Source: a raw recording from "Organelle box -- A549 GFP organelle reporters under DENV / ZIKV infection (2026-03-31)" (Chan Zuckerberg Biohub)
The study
Live A549 human lung adenocarcinoma cells, each well carrying one GFP-tagged organelle marker (SEC61B, TOMM20, EEA1, PEX3, CLTA or RAB11A), were imaged in 3D every 6 h on a spinning-disk confocal, in two uninfected wells, a dengue-virus well and a Zika-virus well.

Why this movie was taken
It is one of 9 fields of the dengue well C1 with this marker, in a collection made to follow organelles over time with and without virus; nobody chose it for what it shows. Left panel: GFP-SEC61B, an endoplasmic reticulum marker, as a maximum projection that may not span the cells' whole depth, shown with gamma 0.7 and fixed contrast; the brightest parts can saturate. Right panel: label-free phase of the same field, one plane, reconstructed from brightfield. 0.352 µm per pixel, so each panel is about 210 µm wide. Only 4 frames, at 0, 6, 12 and 18 h after the first; filming began a few hours after virus was added, dose not given. No channel reports which cells are infected. Cells can move, divide or detach unseen between frames. Bleaching, drift and focus are not corrected. Fields of one well may overlap and are not independent replicates.

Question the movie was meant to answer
Do the ER marker's distribution and brightness, and the cells' number and shape, change over 18 h in the dengue-virus well, and would any change differ from that in uninfected wells?

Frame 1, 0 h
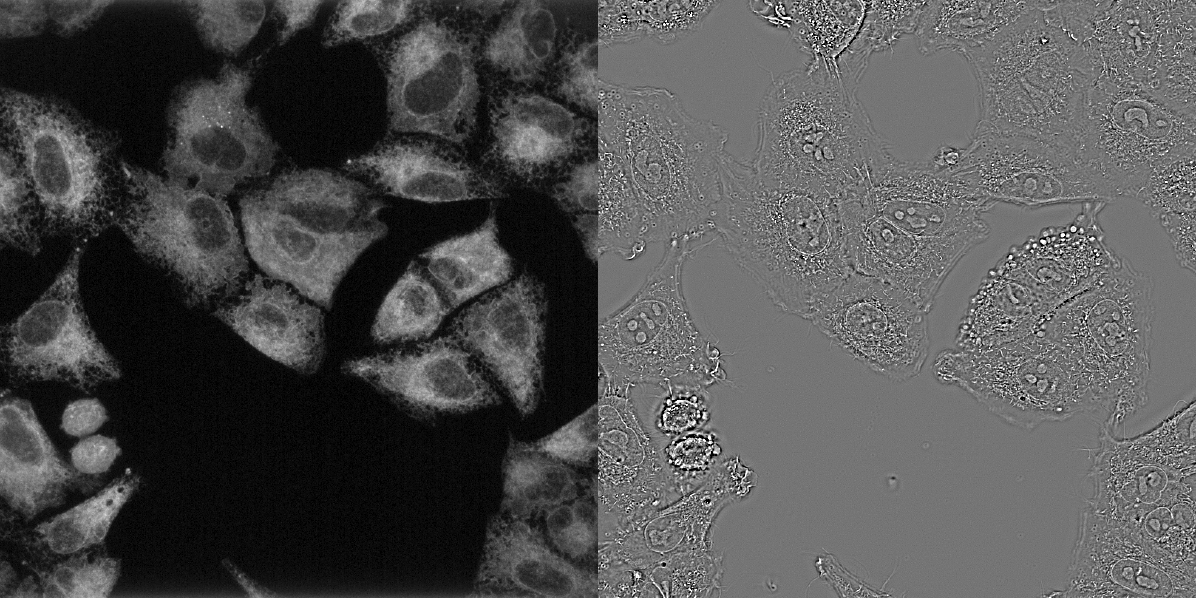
These A549 lung epithelial cells carry GFP on SEC61B, a subunit of the Sec61 channel that passes new secretory and membrane proteins into the ER, so the marker maps the membrane network dengue needs. In other work, the virus enters by endocytosis, its RNA is translated into a polyprotein at the ER, and NS proteins fold ER membrane into replication vesicles and convoluted membranes, usually near the nucleus. The vesicles are too small to resolve here; only coarser redistribution of the marker could show.

A few hours after virus addition, most cells have an ordinary ER: SEC61B outlines the nuclear envelope, is densest around the nucleus where the cell is thick, and opens into a lacy network at the thin margins. Nothing yet singles out infected cells, and differences in brightness probably reflect expression level and cell thickness. The cells are spread in islands with bare substrate between them, leaving room to migrate and divide. Two small, rounded neighbours are probably daughters from a recent division, though detaching or dying cells could look similar. In the four-cell island, two compact cells have brighter ER, and phase shows refractile droplets or vesicles along their outer edge, perhaps lipid or early stress; their cause is unknown.

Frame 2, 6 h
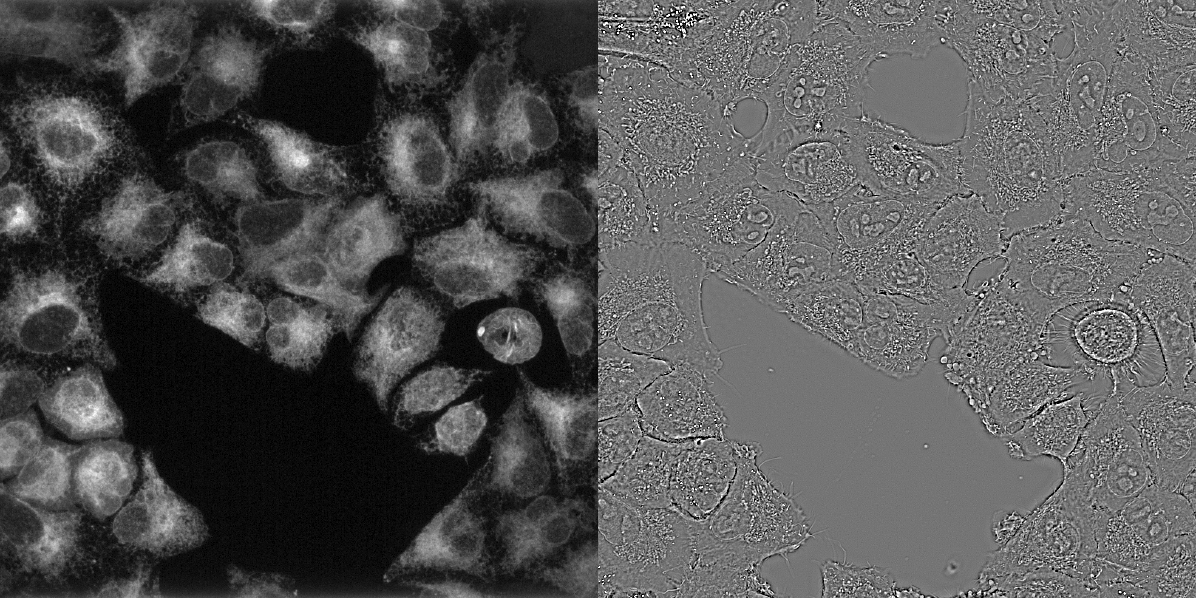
The population is still growing and spreading, with no sign of widespread virus-induced death. Nuclei in the field rise from about 35 to 47, and cells close roughly half of the bare substrate, probably by both division and migration, including from outside the field. One cell has rounded up, anchored by radiating retraction fibres. Its SEC61B forms a peripheral shell and bright streaks beside a dark centre with no outlined nucleus, which fits mitosis: in other cells, GFP-SEC61B is largely excluded from the spindle region and packs densely around it [PMC9066052]. The streaks may be membrane sheets bordering chromosomes or spindle.

The earlier rounded pair is gone, replaced nearby by spread, bright, compact cells. This supports the daughter-cell reading, though six hours is too long to trace identity. The four-cell island has rearranged; its continuous row of droplets has given way to scattered droplets, some still along the edge of the cells that now occupy its place.

A few cells now concentrate SEC61B in a bright patch beside the nucleus. In other work, dengue remodels ER there, but cell thickness or crowding could do the same, and most cells keep a lacy periphery.

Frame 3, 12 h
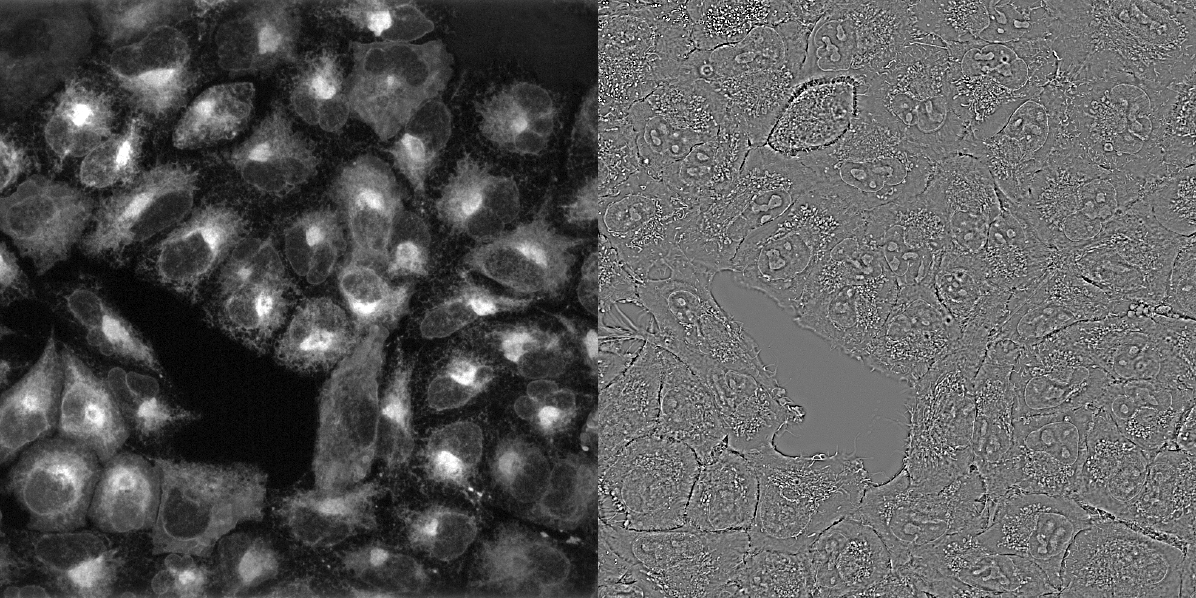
Most cells have now gathered SEC61B-bearing ER into a compact, bright mass beside the nucleus, often in a nuclear indentation, while the ER around it looks sparser. At 6 h this was an exception; by 12 h roughly three-quarters of cells have it, and the share of SEC61B signal in such concentrated patches has risen from about 8% to 20%. Dengue replication probably drives it: in other work, Zika and dengue concentrate ER in perinuclear replication compartments while the rest of the network thins, and in Zika-infected cells these rise from about 16 h after infection [PMC10754076]. The masses may be that remodelled membrane, ER packed around it, or extra ER made under stress; the marker cannot separate these.

Crowding or time in culture explains it poorly. Spread cells bordering the open substrate also have the mass, while two uninfected fields at the same time, one nearly as crowded, keep mostly broad, graded perinuclear ER (under 5% in concentrated patches). A few cells here, including the elongated one at the gap, keep evenly spread ER; they may be uninfected or at an earlier stage.

Cells have meanwhile closed much of the gap, and the mitotic figure is gone. Phase still shows outlined nuclei with nucleoli, so remodelling is not accompanied by widespread death. Many nuclei are notched or lobed, but so are many in the uninfected fields, so the lobes alone do not mark infection.

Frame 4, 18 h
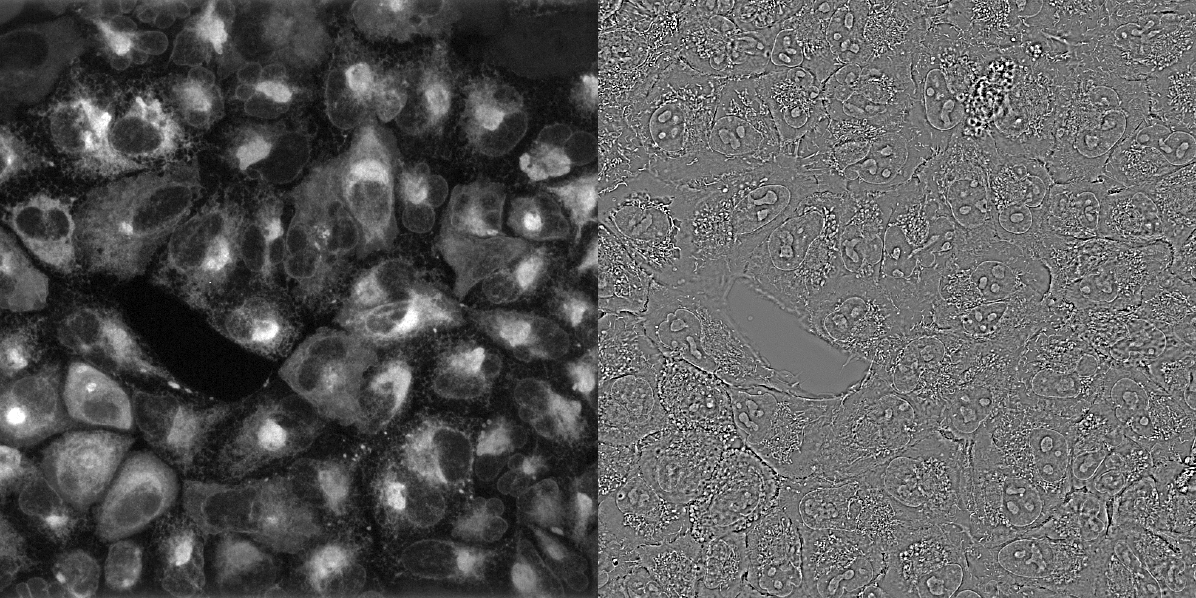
The infected-well cells now hold the remodelled state rather than building it from scratch: most still keep SEC61B in a compact juxtanuclear mass with a thin outer network, and the share of signal in such patches stays near 21%. Uninfected fields at this time still show mostly broad, graded ER, which strengthens the link to the dengue well, although no channel shows which cells are infected. Many nuclei bend or split into lobes around the mass. Multilobed nuclei are also common in the uninfected fields, some around ordinary ER, so lobing is probably a trait of these cells; the mass may sit in an existing notch or deepen it.

The cells still differ. A broad cell beside the gap has mostly even ER with only a faint patch among its nuclear lobes, perhaps an early stage. In a compact group on the other side of the gap, three cells have smooth, diffuse ER, one with only a small bright spot, and phase now shows their cytoplasm crowded with refractile droplets or vesicles. Compact cells in that place held juxtanuclear masses and few such vesicles at 12 h. If they are the same cells, their mass has dispersed as they became vesiculated, possibly a late infected or stressed state.

Meanwhile cells have narrowed the gap to a slit, so spreading or migration continues. One refractile granular clump in phase is probably a dying cell or its debris, but the sheet survives.

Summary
SEC61B marks the ER, where proteins enter the secretory pathway and where, in other work, dengue translates its polyprotein and folds membrane into replication sites. At 0 h, a few hours after virus addition, most A549 cells had an ordinary ER: nuclear envelope, dense perinuclear zone and lacy periphery. At 6 h this still prevailed, but a few cells had a bright patch beside the nucleus, and one rounded cell appeared to be in mitosis. By 12 h most cells had a compact juxtanuclear SEC61B mass, often in a nuclear indentation. At 18 h most kept it, while some neighbours had even or diffuse ER and a compact group had filled with refractile vesicles. Dengue-driven remodelling probably explains the masses: they spread through the population within hours, and two uninfected fields lack them as a common state, but infection was not measured in any cell. Meanwhile cells filled most of the open substrate, by division, migration and spreading, with little visible death.

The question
Largely answered at the level of wells. The ER marker's distribution changed: the share of SEC61B signal in compact bright patches was about 2, 8, 20 and 21% at 0, 6, 12 and 18 h. Two uninfected fields, one from each control well, stayed at 1–5%, while a second dengue field rose from 1 to 16% and a Zika field from 2 to 14%, so the change goes with virus but is not dengue-specific. Brightness rose locally in the mass; mean brightness over cell-covered area rose only about 6%, which suggests redistribution more than a large gain, though projection depth and saturation limit this. Typical brightness over cells fell by about a fifth, mostly by 6 h, and thin dim margins also occur in uninfected cells. Nuclei counted by eye went from about 35 to 47, 59 and 72, a steady doubling that division plus some immigration could supply. Bare substrate fell from 34 to 1%; it also fell in the uninfected fields (29 to 5% and 39 to 19%), so filling in is not virus-specific. Lobed nuclei also occur in uninfected cells. There is one well per virus, so a well effect is not excluded.

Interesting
1. The ER mass sits in a nuclear notch in many cells (12 and 18 h), yet uninfected nuclei are also notched or multilobed around ordinary ER. Probably the mass occupies or deepens a pre-existing hollow near the centrosome; confidence is moderate that lobing itself is not viral, low on deepening. In Zika-infected cells, ER clusters still moved toward the nucleus without microtubules [PMC10754076]. Test: label lamin, DNA and centrosomes, film every few minutes in mock and infected wells, and depolymerise microtubules after entry.

2. The mass appears in most cells between 6 and 12 h, while some neighbours keep even ER. Near-synchrony would fit a first infection cycle, with exceptions uninfected or delayed. I am fairly confident of the timing and the link to virus, less of the cause of the exceptions. Test: stain dsRNA and NS3 or NS4B in the same cells, vary dose, and add a replication inhibitor.

3. A compact group beside the gap has smooth, diffuse SEC61B and many refractile vesicles at 18 h, where compact cells had juxtanuclear masses and few vesicles at 12 h. The mass may have dispersed in a late or stressed state, or different cells may have moved in; I have low confidence in either. Test: film that interval every few minutes with lipid and lysosome dyes, then stain viral antigen.

